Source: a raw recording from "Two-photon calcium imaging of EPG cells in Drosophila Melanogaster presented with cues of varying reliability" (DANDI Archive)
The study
The authors image EPG head-direction (compass) neurons in head-fixed Drosophila walking on an air-supported ball, with a stripe and/or wind as direction cues. They ask how cue reliability shapes the head-direction signal and how cues are combined and learned.

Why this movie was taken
It is one of many recordings; nobody chose it for what it shows. Adult female fly 34 (60D05/GCaMP7f) is in a final block with wind as the only direction cue, in closed loop (moving with the fly's turns), after stripe and wind were paired. GCaMP7f brightens with calcium. The protocerebral bridge runs across the frame; each half maps the full circle of directions. Top: two-photon fluorescence, mean of 12 planes. Bottom: rise above each pixel's 20th percentile in this clip, more smoothed; leftover brain movement also shows there. 183 frames, 0 to 59.49 s, about 0.33 s apart, 3 volumes averaged per frame; rigid motion correction, rotated, possibly mirrored, scale not recorded. The clip is the stretch with most turning among three random ones. Ball heading (cumulative degrees, sampled every 1.5 s): 0 at 0 s, 111 at 6 s, -79 at 7.5 s, near -73 until 16.5 s, 2 at 19.5 s, 195 at 21 s, 339 at 27 s, 316 to 370 until 48 s, 188 at 51 s, 346 at 52.5 s, 251 at 55.5 s, 312 at 58.5 s.

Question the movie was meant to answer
Where in the bridge is calcium high over time, and does that pattern relate to the fly's heading when wind is the only direction cue?

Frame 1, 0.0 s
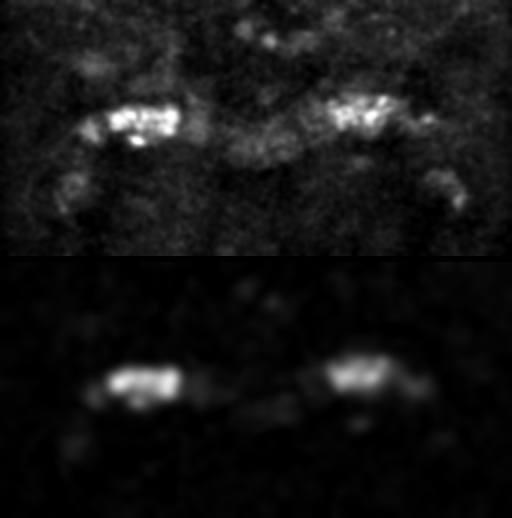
EPG neurons carry the fly's compass. Each takes input in one wedge of the ellipsoid body, the ring-shaped centre not seen here, and sends its axon to a glomerulus of the protocerebral bridge, the arched neuropil crossing the frame. From other work, local recurrent excitation and broad inhibition, partly through Delta7 neurons in the bridge, hold EPG activity to one bump on the ring. Because each half of the bridge repeats the circle, that bump should appear twice. PEN neurons push it round as the fly turns, while ring neurons carrying visual or wind input, the latter originating in the antennae, anchor it through plastic inhibitory synapses. The test now is whether wind alone, after pairing with the stripe, keeps the bump tied to heading.

The compass is already in a single, well-formed state: GCaMP7f reports high calcium in one compact group of neighbouring glomeruli midway along each half, with weaker activity just lateral to each. The medial and outermost glomeruli are dim, as expected if inhibition is suppressing EPG cells tuned to other directions. The two peaks probably represent the same heading. Which heading is unknown, since each fly has an arbitrary offset and 0° is only the starting reference; turns must reveal whether the bump follows.

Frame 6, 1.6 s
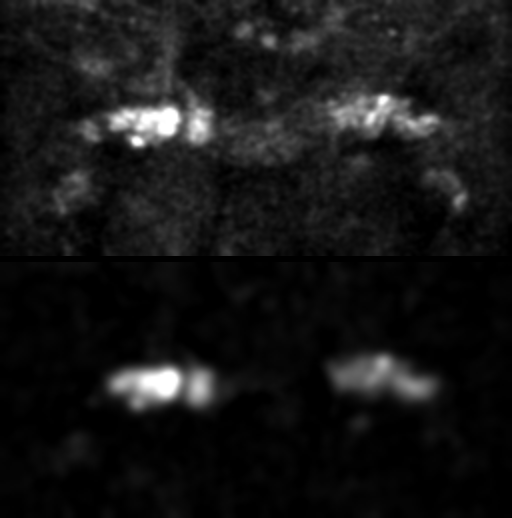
The compass bump has begun to rotate. For the first second or so EPG activity stays nearly in place, then between about 1.0 and 1.6 s calcium rises in the next glomerulus toward the midline in one half and in the next lateral one in the other. Meanwhile it weakens on the trailing side, most clearly in the second half's medial part. Both peaks thus step the same way along the bridge, as expected if one ring bump is read out twice, which supports the earlier interpretation. Dimmer structures nearby stay put, so brain movement is an unlikely cause.

The step probably follows a turn, with PEN neurons of one side exciting EPG cells ahead of the bump while inhibition quiets those behind. The ball heading dips to -29° at 1.5 s, and the bump's centre has moved by about 35°, or three quarters of a glomerulus if each spans 45°, so size and timing both fit. Wind drive or drift could also shift the bump. Its widening may partly reflect GCaMP7f decaying slowly in cells just left behind.

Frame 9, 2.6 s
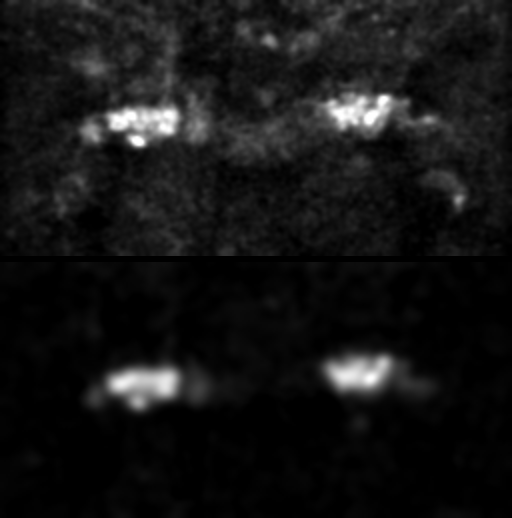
The compass has reversed its step, so the bump is back near its starting place rather than rotating on. EPG activity holds its displaced position until about 2.0 s. By 2.3 s, calcium has dropped sharply in the glomeruli the bump had just entered, toward the midline in one half and lateral in the other, and it is faint there by 2.6 s. The second half's medial part meanwhile brightens again, and a weak lateral shoulder returns in the first half. Both copies again move in the same direction along the bridge, as a shared ring signal should.

The regained calcium in the second half means those EPG cells were driven again, probably by PEN input of the opposite sign: the ball heading rises from -29° at 1.5 s to 19° at 3.0 s, so a small turn and return accounts for the step and its reversal. The bump regains about 30° of that 48°. Wind-driven ring neurons could have helped to pull it back, but nothing here requires them. The quick fall on the other side suggests GCaMP7f lag is under a second here.

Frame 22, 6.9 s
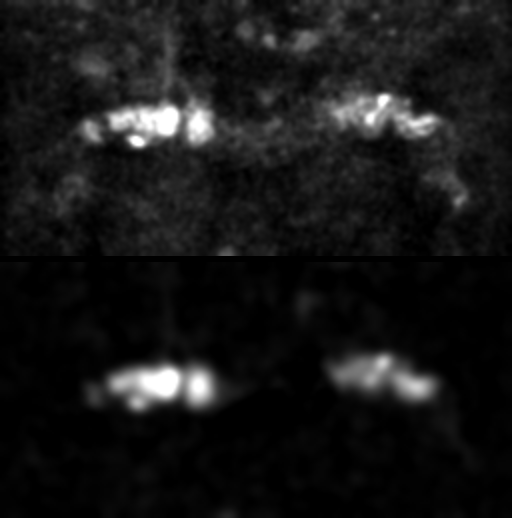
The compass first leans one way, then steps firmly the other. From 3.3 to 5.9 s EPG activity keeps its starting glomeruli but edges laterally in the first half: the next lateral glomerulus gains calcium, the medial part falls, and the glomeruli on that medial side go quiet. The second half likewise strengthens medially and fades laterally, so the bump shifts by about 15°. At 6.2 s the opposite edge strengthens, and by 6.9 s the next glomerulus is strongly active, medial in one half and lateral in the other, while the second half's trailing part dims. This repeats the direction of the first step but is stronger.

PEN drive from turns probably causes both. Heading rises from 19° at 3.0 s to 111° at 6.0 s, matching the lean in direction, although full tracking would need about two glomeruli. It then falls 190° by 7.5 s, and the 6.9 s step goes the way the bump went when heading fell at 1.5 s, so it belongs to the return. The brightening in only one half is unexplained; turn-related asymmetry is one guess.

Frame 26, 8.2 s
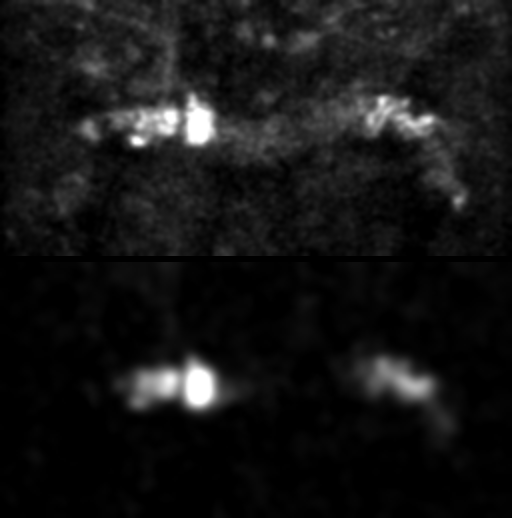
The compass is completing its step: the bump has been handed to the next EPG group along the bridge. By 7.5 s the medial glomerulus of the first half has overtaken its lateral neighbours, which fade through 8.2 s. In the second half, calcium drains from the medial part while the lateral glomerulus holds and weak activity appears farther out, so both copies still move together. A thin process reaching the newly active glomerulus also brightens, probably a primary neurite of the recruited EPG cells.

Recurrent excitation probably sustains the new group while inhibition silences the old one; some of the gradual trailing fade may be GCaMP7f decay. The bump's centre now lies about 70° from its place at 0 s, roughly one and a half glomeruli, which nearly matches the ball's heading of -79° at 7.5 s. The compass therefore registers the net turn almost in full, yet it gets there by a swing of only about 85° while the ball turned 190°, because the preceding 111° excursion was largely missed. A cue pulling the bump to its learned place, or uneven integration of fast turns, could give this result.

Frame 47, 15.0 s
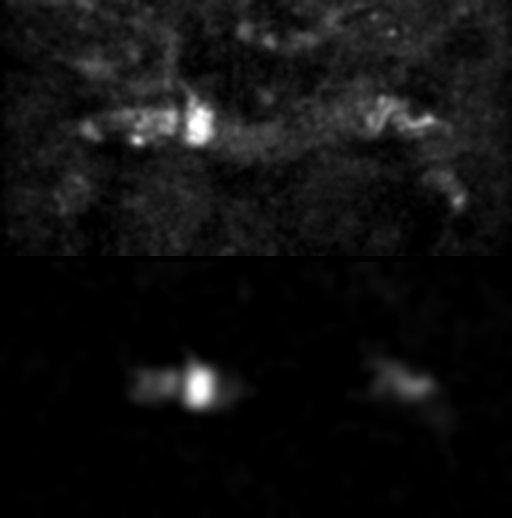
The compass has settled, as an anchored bump should while heading stays near -73°. For almost seven seconds EPG activity stays in the same glomeruli in both halves, without stepping on or returning to its start. Recurrent excitation and inhibition can hold a bump in place on their own, though, so this fits wind anchoring without proving it.

The bump's strength is less steady than its position. Calcium in the first half's medial glomerulus falls until it is nearly level with its lateral neighbour at 10.5 s, recovers by 11.8 s, levels again around 13.7 s and dominates at 15.0 s as the lateral group dims. These recoveries argue against bleaching and probably reflect small shifts of activity between neighbouring EPG groups. The overall weaker signal may reflect less walking, since in other recordings bump amplitude rises with movement, but forward speed is not listed here. The first half stays brighter while heading is flat, which weakens the turn-related explanation for that asymmetry; uneven labelling or sampling is possible.

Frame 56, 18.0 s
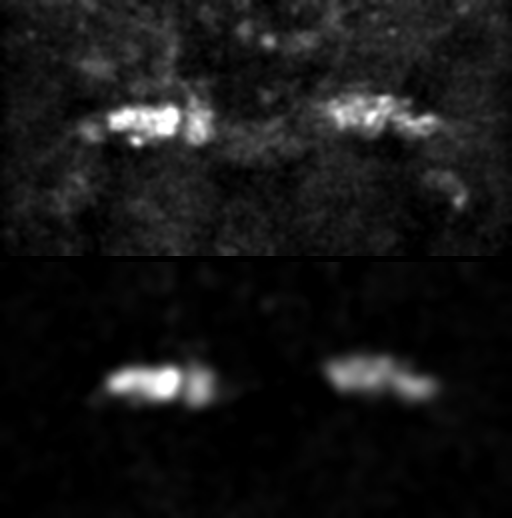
The compass is stepping back toward its starting place, just as the fly leaves its long-held heading. EPG activity stays put until 16.7 s. By 17.0 s the first half's medial glomerulus is fading while its lateral neighbours gain calcium; they draw level by 17.7 s and dominate by 18.0 s. In the second half, the part toward the midline fills in between 17.0 and 18.0 s while the lateral glomerulus stays active, so both copies move together, opposite to the 6.9 s step.

Heading rises from -73° at 16.5 s to -14° at 18.0 s, and the bump moves by about 50°, nearly the full amount, so PEN neurons probably drive this shift with the turn. Self-motion alone could produce it, however, so wind anchoring remains unproven.

The bump also widens and strengthens, perhaps from renewed movement plus GCaMP7f persistence in the old group. The second half's recovery argues against fixed labelling as the whole cause of the asymmetry.

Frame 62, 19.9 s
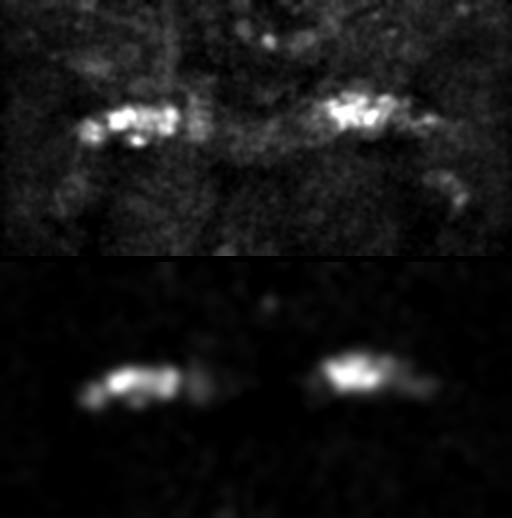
The compass first stalls halfway through its return, then completes the step quickly. Until 19.3 s the bump straddles old and new EPG groups, and the first half's medial glomerulus even regains calcium while the second half's medial part dims. That rise means the old group was driven again, so GCaMP7f persistence cannot account for the bump's width, as I suggested at 18.0 s. By 19.6 s that glomerulus is falling, and by 19.9 s it is faint while the next lateral one lights up. In the second half, calcium concentrates medially and drains laterally, so both copies still move together.

Heading is 2° at 19.5 s and 195° at 21 s, so this handover probably marks the start of that fast turn, with PEN drive pushing the bump and inhibition silencing the trailing cells. Its direction again matches rising heading, though wind and self-motion remain inseparable. The two halves are now about equally active, as they were near 3 to 5 s when the bump sat in these same glomeruli and heading changed far less. The asymmetry therefore seems to follow where the bump sits, as unequal labelling or sampling of offset EPG groups would produce, rather than turning.

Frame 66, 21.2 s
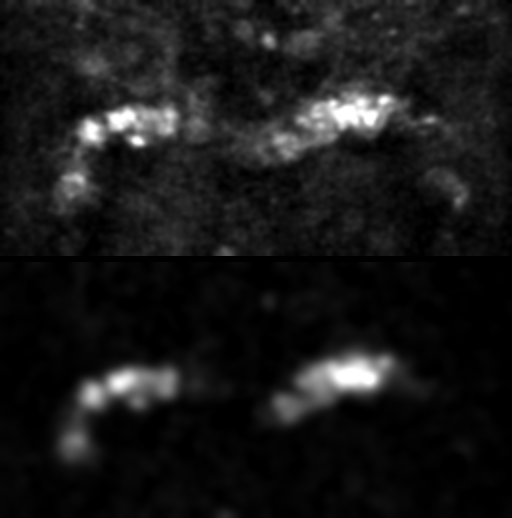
The compass is being pushed well beyond its starting place, but the bump stretches rather than moving as a unit. In the first half, calcium rises in the next lateral EPG group by 20.6 s, and the outermost glomerulus, silent until then, lights up through 21.2 s. In the second half, activity spreads toward the midline in two stages at the same times, so both copies lead in the same direction.

Heading climbs from 2° to 195° between 19.5 and 21 s, so PEN neurons probably recruit EPG cells ahead, in the direction expected for rising heading. The brightest group nevertheless stays near the old position, and the leading edge gains only about two glomeruli, where full tracking would need roughly four. The trailing edge dims until 20.6 s, then partly recovers in both halves. GCaMP7f persistence cannot explain that recovery; incomplete inhibition, a brief reversal or wind input holding the old group are possible. Strong self-motion drive alone therefore has not yet carried the whole bump round.

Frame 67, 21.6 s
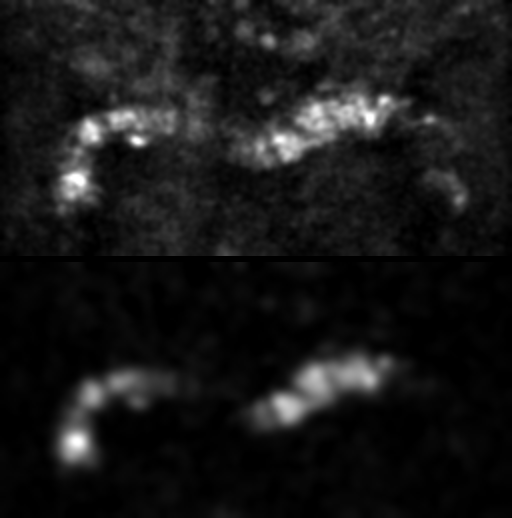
The compass has now handed its peak forward, so the stretch at 21.2 s was a handover in progress. Within one 0.33 s frame, the outermost EPG group of the first half becomes that half's strongest. The formerly dominant group fades sharply and the more medial trailing part nearly disappears, while the glomerulus between them dims only modestly. In the second half, calcium rises in the leading glomerulus near the midline and begins to appear just beyond it as the old lateral peak weakens, so both copies again shift the same way.

Strong PEN drive from the fast turn (195° at 21 s) probably charged the leading cells until recurrent excitation and inhibition tipped the competition toward them. The trailing cells' simultaneous decline weakens my suggestion that wind was holding the old group. GCaMP7f decay probably leaves part of the remaining tail, most obvious in the second half, where the bump is still broad. The bump's centre advances by about 45° in this single frame and now lies about 85° beyond its place at 0 s, less than half of the turn, so the compass lags or under-rotates.

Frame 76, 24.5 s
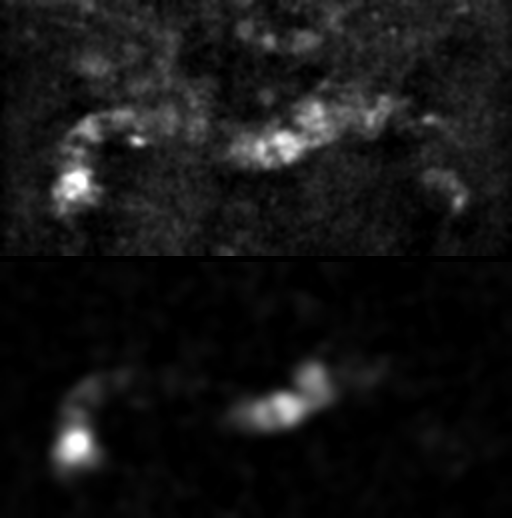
The compass consolidates its forward move, but with a brief step back on the way. By 22.2 s the lateral tail in the second half has mostly faded, so some of it was probably GCaMP7f decay. Around 22.9 s that tail regains calcium and the trailing of the two main EPG groups overtakes the leading one, while the first half's outermost glomerulus dims relative to its medial neighbour. Because both copies slip back together, the ring bump itself probably wavered, from a small counter-turn or network drift.

From 23.5 s the leading groups win again. By 24.5 s the first half's activity is concentrated in the outermost glomerulus, and the second half's spreads closer to the midline as its trailing group fades. Heading rises overall from 195° at 21 s to 339° at 27 s, so renewed PEN drive fits. With the bump now at one end of the first half, further rotation should make it reappear at the opposite end; no such wrap is visible yet.

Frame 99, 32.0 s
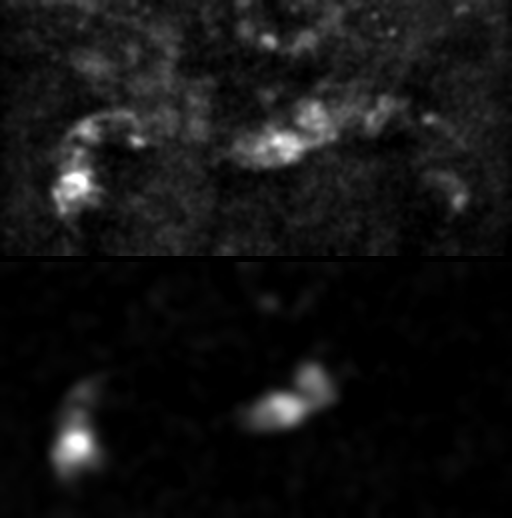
The compass has settled again, but probably at the wrong place for a wind-anchored map. EPG activity stays centred on the first half's outermost glomerulus and the second half's medial part for over seven seconds. The only clear shift is small: by 27.1 s the second half's trailing group dims strongly while its leading medial part holds, and the first half's tail thins. From 28.1 to 32.0 s the trailing group regains calcium and the medial tip fades, so these cells were driven again. Heading slips from 339° at 27 s to 325° at 31.5 s, so a slight counter-turn fits, though at this size network drift would look the same.

Heading reached 339° at 27 s and stays within about 20° of that, close to its direction at 0 s and 19.5 s. An anchored bump should therefore be near its starting glomeruli, yet it sits about 130° away, roughly three glomeruli, with no wrap seen. The fly has turned nearly full circle while the bump under-rotated, and wind has not corrected the new offset. Recurrent dynamics alone could hold it there, so the earlier stability at -73° is weak evidence for anchoring.

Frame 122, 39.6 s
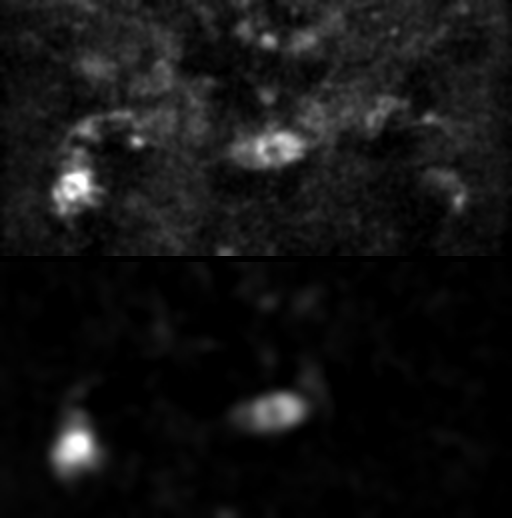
The compass keeps its shifted position and tightens rather than returning to its starting glomeruli. EPG activity stays in the first half's outermost glomerulus and near the midline in the second. The trailing group in the second half weakens at 33.3 s, rebounds by 36.0 s to nearly match its leading neighbour, then fades through 39.6 s until it is almost silent. The first half's tail is also a little fuller at 36.0 s and thinner by the end, so the shared ring bump probably wavered back and then edged forward. The rebound requires renewed drive, from a small turn or network drift, and the slow fade outlasts the GCaMP7f lag seen earlier, suggesting gradual loss of drive or stronger inhibition.

Calcium persists at the midline side of the medial group, possibly reaching the first half's innermost glomerulus, but the second half's outermost glomerulus stays dim, so a wrap is not established. With heading still within 316 to 370°, this small forward shift carries the bump farther from its starting place, and wind shows no sign of resetting it.

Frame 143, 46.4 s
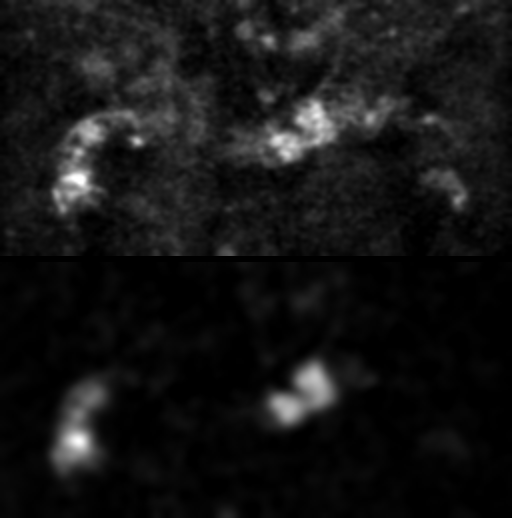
The compass first weakens in place, then leans forward and steps back toward its starting glomeruli. From 39.6 to 43.1 s EPG calcium falls by about half in both halves without clear travel, as if drive to the ring had dropped, perhaps because the fly walked less; heading hardly changes from 40.5 to 43.5 s. At 44.5 to 44.8 s activity recovers, spreads toward and probably across the midline, and lights the second half's outermost glomerulus to about a third of the first half's peak. Those cells lie at opposite ends of the repeated map, so this is the first sign of the expected wrap, though brief. One of the small bodies above the bridge brightens with it, probably the soma of a recruited EPG cell.

By 46.4 s the midline-side activity is lost, while the trailing group flares in the second half and the first half's tail refills. Heading rises from 344° at 43.5 s to 370° at 45 s, then falls to 316° at 46.5 s. The bump goes forward about 35° and back about 60°, so PEN drive from a small turn and return explains both in direction and nearly in size. No wind correction is needed, although this shift does bring the bump nearer its original alignment.

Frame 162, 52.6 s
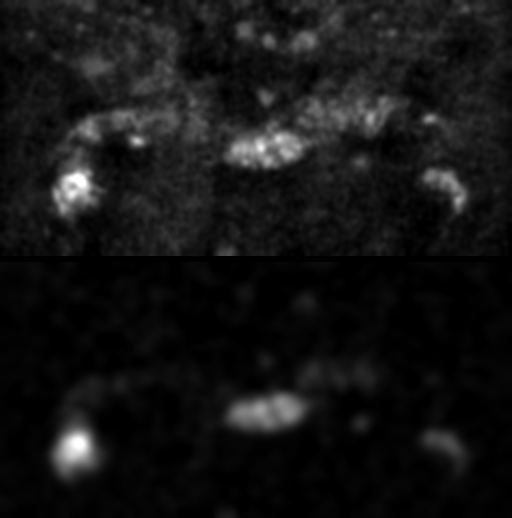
The compass follows a large turn and its return, though at reduced size. EPG activity slips a little further back until 47.7 s. At 48.4 s calcium drops in the second half's trailing group and rises at the midline, while that half's outermost glomerulus lights faintly, as heading stands at 342°. By 49.7 s this reverses, and through 51.6 s activity stretches backward, laterally in the second half and along the first half's tail. By 52.6 s the tail has collapsed and the midline and outermost glomeruli are active together again, a partial wrap no stronger than at 44.8 s.

Heading falls to 188° at 51 s and rises to 346° by 52.5 s, so PEN neurons probably recruited cells behind the bump, then ahead. The bump's centre goes back about 50° and forward about 70°, where about 155° each way, or three and a half glomeruli, would be needed. The leading groups stayed active throughout, so part of the backward leg was widening. The fast tail loss suggests active inhibition.

The bump returns to its shifted alignment or slightly beyond. Wind could be anchoring a new offset, but self-motion alone would suffice.

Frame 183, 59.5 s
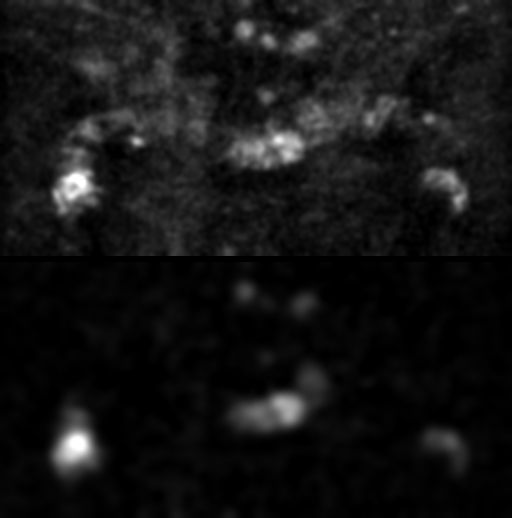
The compass makes one more backward-and-forward swing, and the wrap becomes unmistakable. Through 55.6 s EPG calcium moves back: the second half's next lateral group lights up while its outermost glomerulus nearly goes silent. By 56.9 s that trailing group is lost, the midline side strengthens and the outermost glomerulus flares to exceed the first half's peak, so activity leaving one end of the map re-enters at the other.

Heading falls from 346° at 52.5 s to 251° at 55.5 s, then rises to 351° at 57 s and slips to 312° at 58.5 s. The bump goes back about 45°, forward about 80° and back about 40° as the outermost glomerulus dims, so all three legs fit PEN drive and only the first is clearly undersized. Small bodies above the bridge brighten with the wrap; one lags the outermost glomerulus slightly and dims more slowly, as the soma of a recruited EPG cell would if calcium clears slowly there.

Over the clip the bump follows turn direction closely and many small turns almost in size, but loses much of the fast ones, and ends about 150° from its original alignment. That fits self-motion updating with weak wind anchoring, though one minute cannot exclude a relearned offset.

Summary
EPG neurons hold the fly's sense of heading as one activity bump on a ring, which the bridge reads out twice. From other work, recurrent excitation and inhibition sustain the bump, PEN neurons rotate it during turns, and ring neurons anchor it to cues. GCaMP7f showed a bump midway along each half at 0 s. EPG activity made a small step and return by 2.6 s, moved about one and a half glomeruli (70°) by 8.2 s, stayed there until about 16.7 s, then returned by 19.9 s. During a fast turn the bump stretched forward at 21.2 s and handed its peak on at 21.6 s. It then held near the first half's outermost glomerulus and the second half's midline side, with small wavers, and weakened by half near 43 s. Later turns moved it back and forth, and it wrapped onto the second half's outermost glomerulus, briefly at 44.5 s and clearly at 56.9 s. Both copies shifted together throughout, supporting a single ring signal. The bump ended about three glomeruli from its start.

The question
This movie answers the question partly. Where calcium is high is clear: one group of neighbouring EPG glomeruli per half at most times, mid-bridge at 0 s, displaced at 8.2 s, and near the ends of the map at 32.0 and 59.5 s. The relation to heading is real. The bump moved the way heading moved in 14 of the 15 sampled intervals with turns above 30°, and until 19.5 s, apart from the missed 111° excursion at 6 s, its position roughly matched heading in degrees, including the 75° displacement at -73°. But it gained only about 110° while heading rose 244° from 19.5 to 22.5 s. Headings near 0° (or 360°) therefore went with places about 130° apart at 0 and 32.0 s, so the offset shifted. Self-motion could explain the tracking. Wind anchoring is not demonstrated, and sparse heading samples limit the test. The loss is not special to wind: in a recording of this fly labelled stripe alone, a spin of about 290° moved the bump less than 90°.

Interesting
First, small turns were followed at about 70% of their size, but turns above 60° within 1.5 s at only about a third, and during the fastest sustained turn the bump stretched, then switched its peak within one frame (21.2 to 21.6 s). PEN drive may saturate; a published model of this circuit shows bump velocity saturating at high turning speed (PMC5440168). I am fairly sure of the stretch and the loss, less of the cause, since GCaMP7f decay, frame averaging and the 1.5 s heading samples blur fast turns. Faster imaging with continuous heading, and PEN or Delta7 silencing, would test it.

Second, the brighter half changed: the first at 6.9 to 15.0 s, the second from about 21 s. Bump position accounts for most of this and turning speed for almost none, so unequal labelling or sampling of particular glomeruli is the likely cause. A calcium-independent marker would confirm it.

Third, a small body above the bridge brightened each time the second half's outermost glomerulus did (near 45, 53 and 57 s), slightly late and decaying more slowly, and it followed the same glomerulus in the stripe recording. It is probably the soma of EPG cells serving that glomerulus. A thin process that brightened beside the active glomerulus near 8.2 s may be a neurite. My confidence is moderate; single-cell labelling or photoactivation would identify them.

